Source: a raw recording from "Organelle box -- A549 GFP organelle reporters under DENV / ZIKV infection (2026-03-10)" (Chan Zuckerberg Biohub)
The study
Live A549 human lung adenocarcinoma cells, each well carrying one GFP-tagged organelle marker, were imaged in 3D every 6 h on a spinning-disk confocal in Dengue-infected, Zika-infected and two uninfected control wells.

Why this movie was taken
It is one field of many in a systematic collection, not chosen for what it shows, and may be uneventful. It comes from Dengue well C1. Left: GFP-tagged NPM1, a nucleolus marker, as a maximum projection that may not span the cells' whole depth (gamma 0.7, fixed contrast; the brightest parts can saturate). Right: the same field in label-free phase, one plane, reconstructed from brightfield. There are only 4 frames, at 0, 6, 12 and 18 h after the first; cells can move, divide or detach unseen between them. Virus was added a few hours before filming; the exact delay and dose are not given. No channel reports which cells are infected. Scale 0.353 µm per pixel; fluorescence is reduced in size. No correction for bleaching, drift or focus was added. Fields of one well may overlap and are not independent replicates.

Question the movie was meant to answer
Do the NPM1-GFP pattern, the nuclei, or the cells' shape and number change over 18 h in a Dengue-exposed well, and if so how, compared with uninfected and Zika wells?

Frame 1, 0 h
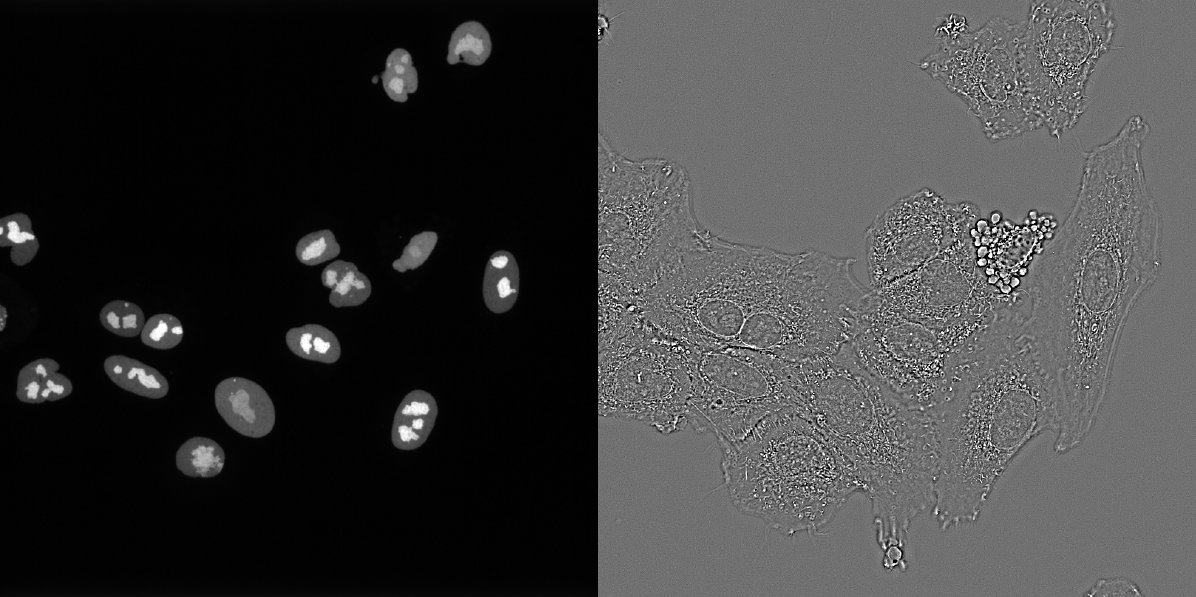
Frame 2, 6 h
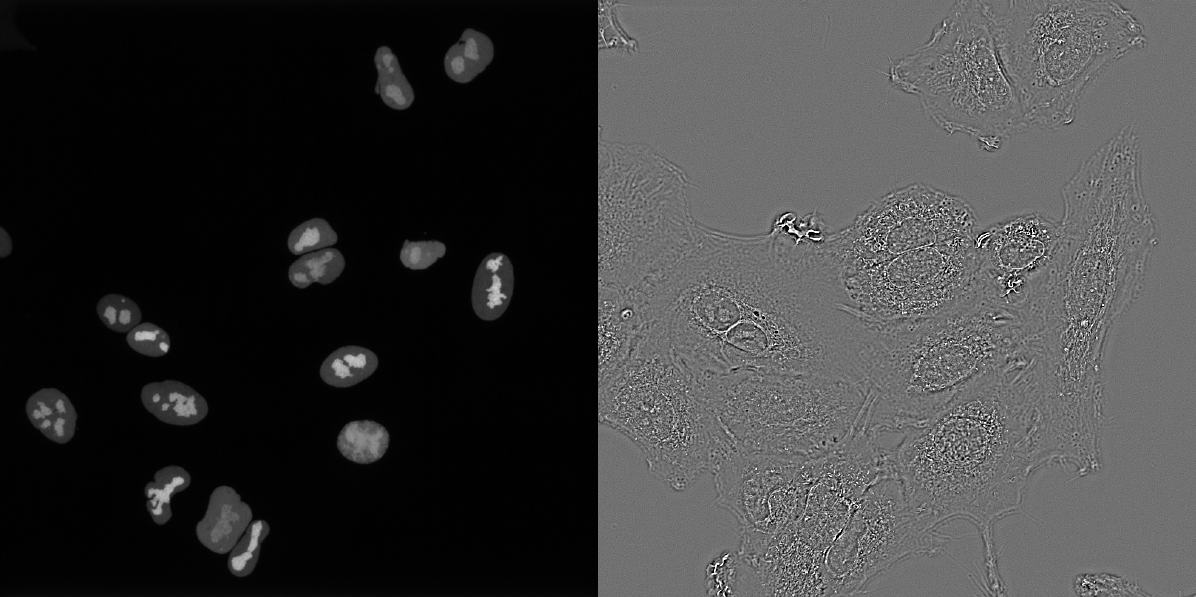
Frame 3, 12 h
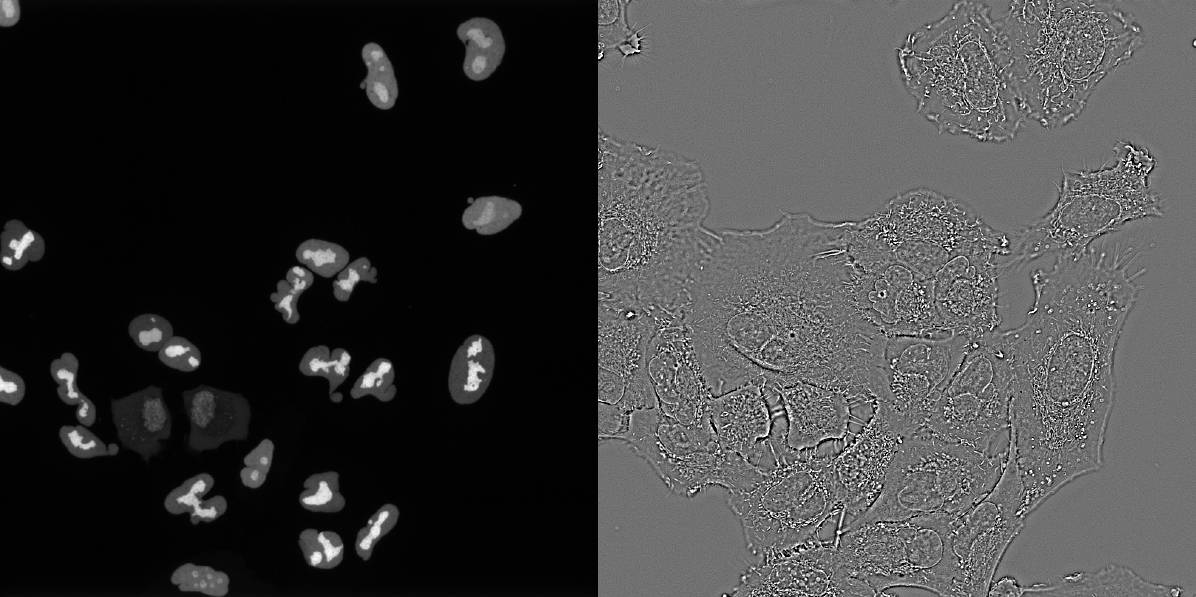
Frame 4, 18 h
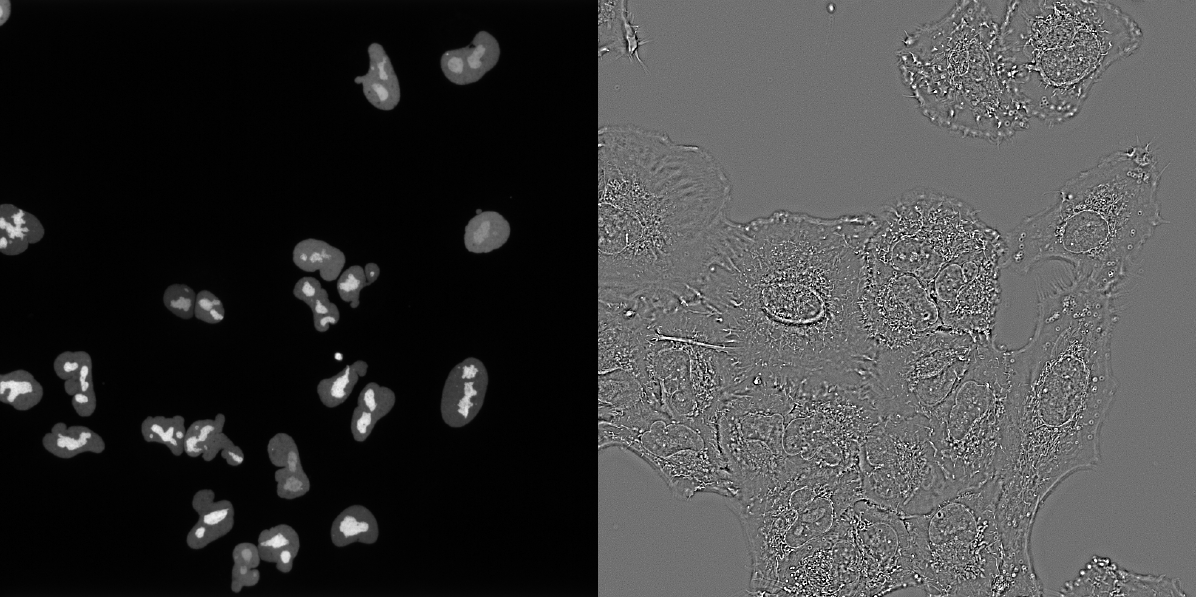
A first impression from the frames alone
A daughter nucleus that was compact and oval just after mitosis is deeply lobed 6 h later, and its long lobe points away from its sister. Seen: at 12 h both finely granular nuclei are compact and roughly oval while NPM1 is still in the cytoplasm. At 18 h a pair at nearly the same place has cleared cytoplasmic NPM1, and one nucleus has a long side lobe with its own nucleolar patch plus a second short spike. The lobe lies on the side away from the probable sister. Known: chromatin bridges usually leave extensions facing the sister. Inference: this lobing arose while the nucleus expanded in G1, through uneven lamina assembly, cytoskeletal squeezing or crowding, and not from an anaphase bridge. This counts against the faulty-segregation explanation favoured in the notes, at least for this cell. A lagging chromosome near the pole remains possible.

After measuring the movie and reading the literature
Compact newborn nuclei turn lobed within six hours
In one pair of probable sister cells in a dengue-exposed well, both nuclei looked small and oval just after division and lobed six hours later, but neither when the lobes began nor what caused them can be read from these images.

What cannot be tested comes first: there is no z stack, DNA, lamin or infection label, and frames are 6 h apart. Maximum projection alone could hide a folded lobe at 12 h.

Seen, in one pair: at 12 h two granular oval nuclei (76 and 83 µm², solidity 0.93-0.94) lie in cells with cytoplasmic NPM1. At 18 h the probable same pair has cleared it and measures 147 and 213 µm², solidity 0.89 and 0.80. The change survives threshold and blur changes. The reader's long lobe is real, 155° from the sister direction. But both nuclei are lobed, and 3 of 6 protrusions lie on the sister-facing half. The observation holds for 2 of 2 nuclei.

The inference has two parts. Timing is partly supported. No bridge or sizeable second body is visible at 12 h, and 0 of 4 nuclei from two uninfected early-G1 pairs became lobed (0.973-0.988). Against it, the 12 h outlines are already slightly rougher than control early-G1 nuclei (0.934, 0.942 against 0.951-0.974), one control pair may be at a later stage, and the other is cut by the frame edge. Direction does not support it: with three further pairs assigned by proximity, the largest lobe points away in 4 of 8 nuclei, and nuclei may rotate.

For infection, evidence is suggestive only. After visible mitosis, 4 of 5 assignable DENV_14 nuclei but 1 of 4 uninfected nuclei fell below 0.92. The uninfected exception (0.886) shows that infection is not needed. At field level, 41-43% of main-movie nuclei are below 0.92 at 12-18 h, 17-36% in DENV_14, 24-31% in ZIKV_5 and 0-18% in uninfected fields (watershed). DENV_14 was already 23% at 0 h and peaked at 53% at 6 h, so there is no steady rise. One well per virus makes well and infection inseparable. Mitosis is not always needed either: two isolated undivided nuclei lost solidity, while one large undivided nucleus stayed smooth.

I commit to lobes mostly deepening in early G1, about 60%; a hidden or shallow lobe at 12 h is about 30%. Cause is untested: lamina, microtubules, polar organelles and missegregation all remain open.

The record reports nothing on nuclear shape. The nearest paper, PMC13761373, already shows blebs arising from normal nuclei within 12 h of mitosis. Lobulation without evident missegregation and flavivirus effects on the nucleus are also in print. What is left is one pair showing a known kind of sequence in a dengue-exposed well.

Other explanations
1. Lobe already present at 12 h, folded in z or shallow, and unfolded later: about 30%. For: projection; rougher 12 h outline. Against: no second mass seen.
2. Segregation fault (bridge, lagging or polar chromosome): about 20%, overlaps with 1. For: the long lobe has a neck and its own nucleolar patch. Against: no bridge and no large separate body at 12 h. Direction does not decide: 3 of 6 protrusions here face the sister half; over this pair and three pairs assigned by proximity, the largest lobe points away in 4 of 8 nuclei, and nuclei may rotate in 6 h.
3. Viral ER or other polar-side organelles indenting the nucleus: about 20%, compatible with the preferred timing. For: published kidney-shaped ZIKV nuclei (cited in PMC7354628); dark, dot-rich polar cytoplasm at 12 h. Against: no organelle or viral label; several narrow lobes, not one concavity.
4. Crowding or squeezing: about 10-15%. Against: two isolated undivided nuclei also lost solidity (0.952 to 0.873; 0.950 to 0.908), while a large undivided one stayed at 0.977-0.978. The first two also speak against a strictly post-mitotic origin of lobing in general.
5. Different cells at 18 h: about 7%.

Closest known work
NEAREST, PMC13761373 (opened): NLS-GFP time-lapse of mouse fibroblasts; blebs form from normally shaped nuclei in interphase, typically within 12 h of mitotic exit. Same: deformation appearing after a normal early nucleus. Left as new: only that a similar sequence, with broad lobes rather than blebs, is seen in one A549 pair in a dengue-exposed well.
PMC4350100 (opened): YB-1 knockdown HeLa, about 20% lobulated nuclei from faulty envelope reassembly and stray microtubules, segregation judged probably correct. Same: post-mitotic lobes without missegregation. Differs: knockdown.
PMC7072206 (opened): TPX2 excess, persistent microtubules, defective lamin B1, doughnut-shaped daughter nuclei. Differs: shape and cause.
PMC7354628 (opened): DENV and ZIKV alter nucleoporins and envelope; cites kidney-shaped ZIKV nuclei and NS3-linked extrusion sites. Differs: not followed through mitosis.
PMC11103583, PMC11796389 (opened, passages only): ANKLE2, bound by ZIKV NS4A; its dysfunction disturbs envelope reassembly. Lead only.
PMC10308086 (opened): nuclei round after mitosis then deform; excess lamina area.
PMC7708632 (abstract only): multilobulated nucleus after endomitosis on cohesin loss.

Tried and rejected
Lobe direction as a test of missegregation: run and non-diagnostic (3 of 6 protrusions; 4 of 8 largest lobes). Automatic lobe angle in a check missed the long lobe (opening radius too small); replaced by a check. DENV_14 frame 2 pair mis-segmented in that dim frame, not used. Control early-G1 thresholds in a check were too high, redone in a check. In a check the watershed split strongly lobed DENV_14 nuclei, so unsplit values from checks are used (0.708, 0.717). One DENV_14 metaphase has only one assignable daughter; the other candidate (0.975, edge) may be an older nucleus. If it is a daughter, the DENV_14 count is 4 of 6. The granular nucleus in main frame 2 at (362,441) could not be matched to one daughter pair and was left out.

